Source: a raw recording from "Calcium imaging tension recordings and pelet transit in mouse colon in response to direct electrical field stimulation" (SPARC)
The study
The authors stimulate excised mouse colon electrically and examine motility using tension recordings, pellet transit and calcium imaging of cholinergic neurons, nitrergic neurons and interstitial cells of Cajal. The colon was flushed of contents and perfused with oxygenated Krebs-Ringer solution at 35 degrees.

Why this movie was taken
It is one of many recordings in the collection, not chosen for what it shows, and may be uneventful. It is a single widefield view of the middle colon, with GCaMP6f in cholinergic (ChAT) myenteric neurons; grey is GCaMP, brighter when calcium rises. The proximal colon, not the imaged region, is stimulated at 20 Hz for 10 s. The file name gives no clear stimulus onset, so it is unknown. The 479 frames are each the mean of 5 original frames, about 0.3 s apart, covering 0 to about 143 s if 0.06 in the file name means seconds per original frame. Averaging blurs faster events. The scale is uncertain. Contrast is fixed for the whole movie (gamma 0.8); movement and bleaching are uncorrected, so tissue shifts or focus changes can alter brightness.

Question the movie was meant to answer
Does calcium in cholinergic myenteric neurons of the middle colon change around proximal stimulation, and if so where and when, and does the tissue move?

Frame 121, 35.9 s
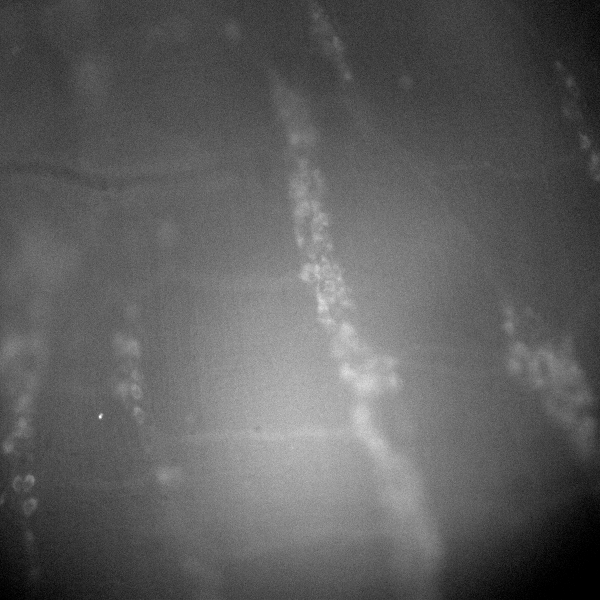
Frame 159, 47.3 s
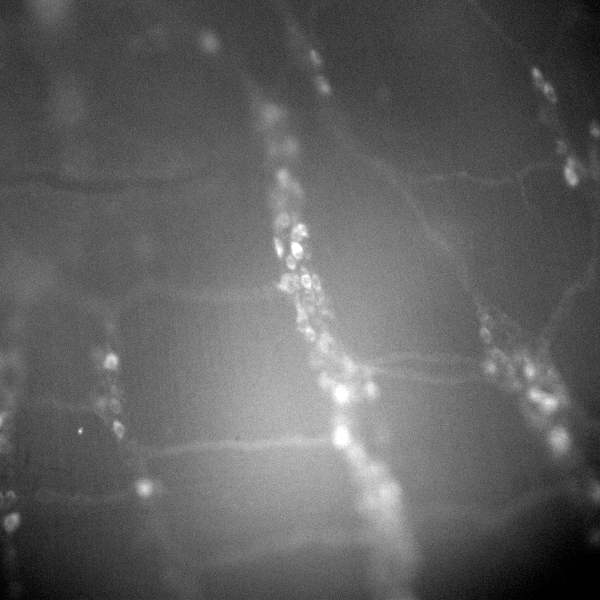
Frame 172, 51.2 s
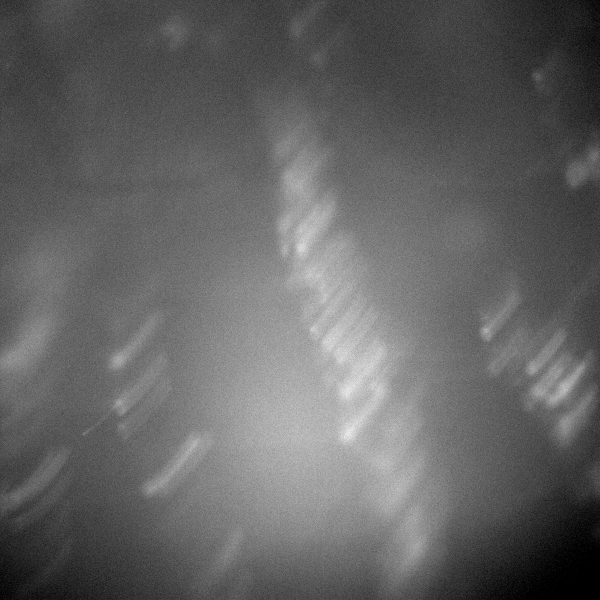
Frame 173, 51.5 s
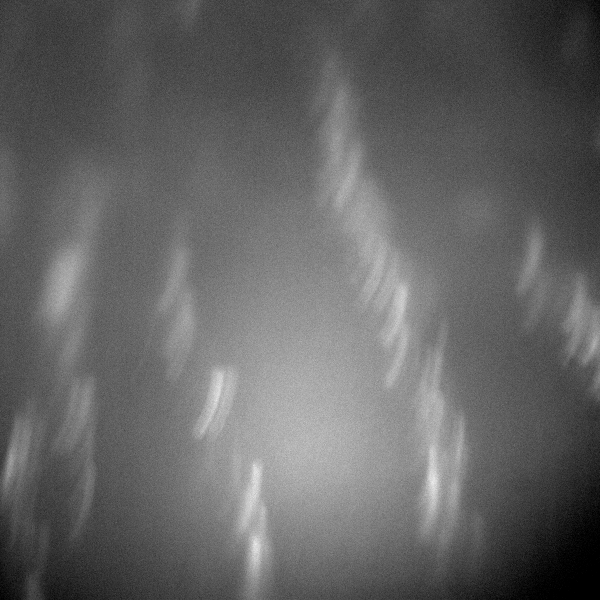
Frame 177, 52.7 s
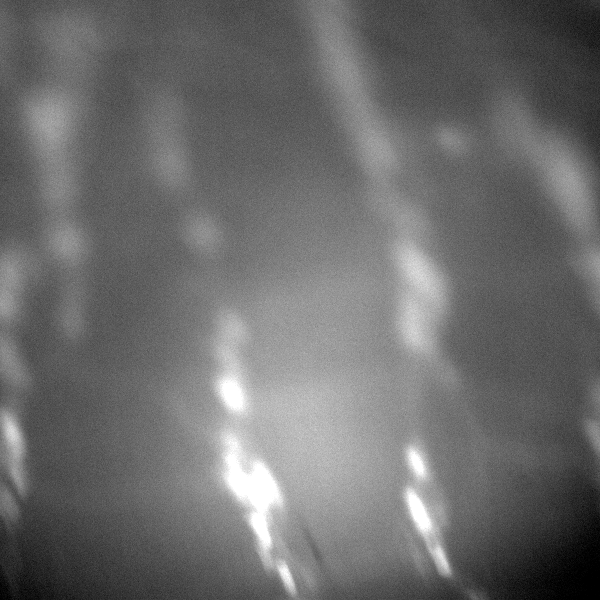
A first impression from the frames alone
Shared cholinergic response has two phases with partly different neurons before any large movement. Seen: scattered single-cell firing gives way at about 37 s to brightening in every ganglion. Near 40 s the leading cells include the lower part of the long ganglion, the small left ganglion and the touching pair. By 44.9 s many have dimmed, while by 47.3-48.8 s cells in the right-hand ganglion and other parts of the long ganglion are brighter. Inference: the first phase may be input locked to the presumed proximal train, and the second a motor programme recruited before contraction. Known: middle-colon cholinergic neurons respond to proximal stimulation, and many fire before movement (PMC11937701). A single smooth response with cells of differing latency is the main alternative.

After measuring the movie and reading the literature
Gut neurons fire in two waves before contraction
In one recording of mouse middle colon, 54 of 81 traced nerve cells lit up together about 37 seconds in, and 17 others brightened only in the last several seconds before the gut wall contracted; what caused either wave was not recorded.

What cannot be tested comes first: the movie carries no stimulus pulse, there is no unstimulated or immobilised control, and the pattern is strong in one movie only. Stimulus locking and motor drive are therefore inferences.

What is seen is two waves of activity in cholinergic neurons before the wall contracts. In 81 traced cells, the responding group leaves baseline at frame 127 (about 37.6 s), peaks near 40 s, sags, and climbs again until gross movement at about 51 s. Twenty-one cells join only the first wave, 17 only the second, 16 both with a trough, 17 stay on, and 10 do neither. Of 72 onsets, 50 are early and 22 late, and two groups fit better than one. The first reader's observation holds.

Several measurements weaken it. Cells also fire spontaneously, and about 6 of the 22 late onsets would be expected by chance. The number of cells with a clear trough falls from 34 to 9 as the threshold rises. Pairs of neighbours changing in opposite directions drop from 42 to 20 or 18 when local background subtraction is removed. A debris speck dims during the trough, so trough depth is uncertain; it is about as bright in the early and late windows, where 20 cells still fall and 37 rise by over 10%. The tissue slides about 25 px as the second wave builds, so the wave precedes large movement, not all movement. Frame averaging is too short to create the waves.

The first wave appears in all three other cholinergic movies and in the nitrergic one. The second does not: two of the three decay, one rises weakly.

My reading is that the train ran from about frame 124 to 158, using the published latency. The first wave is then a descending volley that fades during the train, followed by recruitment before a contraction 3-5 s after it. The first wave's onset may thus be locked to the stimulus, but its duration is not. Sensory firing caused by the slide, or the published early subtype, remain open.

The closest paper I opened, PMC11937701, reports rapid responses to proximal stimulation in every case, and in 11 of 16 a slow accumulation before a contraction that follows the train. This movie is mainly an example of that. What remains new is the fading of some cells and partial exchange of membership, in one movie.

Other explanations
1. Second wave is the published 'early' subtype tied to the initial longitudinal movement (0.4; compatible with the main reading). For: 25 px slide over frames 131-163; early cells begin around the initial movement. Against: late onsets are spread over 147-168, up to about 7 s before gross movement, against -0.5 s in the paper.
2. Mechanosensory firing driven by the slide (0.2). Not excluded: the slide precedes and overlaps the second wave.
3. Single response with a latency continuum (0.1). For: 17/81 sustained, late onsets scattered. Against: likelihood-ratio and gap tests, with the gap chosen post hoc.
4. Spontaneous firing makes the late group (0.05 for all of it). Predicts about 6 of 22 late onsets, not 22.
5. Refocusing or registration as main cause (0.07). For: a debris speck dims during frames 144-156 (mean peak 229, 190, 248 in early, trough and late windows) and the right ganglion sharpens, so trough depth and late brightening are partly contaminated. Against: early and late windows have similar focus there (229 and 248), yet 20 cells fall and 37 rise by over 10% relative to the patch. This speck samples the left of the field only.
6. Rebound at train end (0.1). 17 of 22 late onsets come before or at frame 159, most before the inferred end at 158; the true end is unknown.

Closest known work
PMC11937701 (opened; large parts of Results, Conclusions, some Methods): same tissue, indicator, stimulus and sequence of fast response, later recruitment before movement, contraction after the train. Left as new: in one movie, 21/81 cells fade without a second wave and 17/81 join only the second, where the paper speaks of accumulation and persistence.
PMC4639702, PMC8365335, PMC9232139: abstract openings seen in searches only, not opened; leads on motion tracking, ChAT-GCaMP6f responses and slow EPSPs.

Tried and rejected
Came out against the reading: trough class unstable with threshold (34 at 6, 9 at 15-20); opposite pairs halve without local background subtraction (42 to 20 or 18), so the first count was partly a processing effect; about 6 of 22 late onsets expected from spontaneous firing; no strong second wave in 0 of 3 other ChAT movies; late fresh onsets in other4 (5/68) are hardly above its baseline (2/68); focus speck dims during the trough.
Checked as artefact: no duplicate frames in four movies. Averaging of 5 frames (0.3 s) cannot create waves 10 s apart but hides fast oscillation and onset order within 0.3 s. Widefield projection mixes overlapping cells, so a 'both' cell may be two cells; merging peaks under 14 px changed little. The excerpt was whole for this movie. Saturation is 312-857 of 360,000 pixels, clipping peaks only. Gamma was undone in the checks of checks.
Could not be run: pulse timing, raw frames, trains of other lengths, immobilised tissue, an unstimulated control, repeats in the same cells.

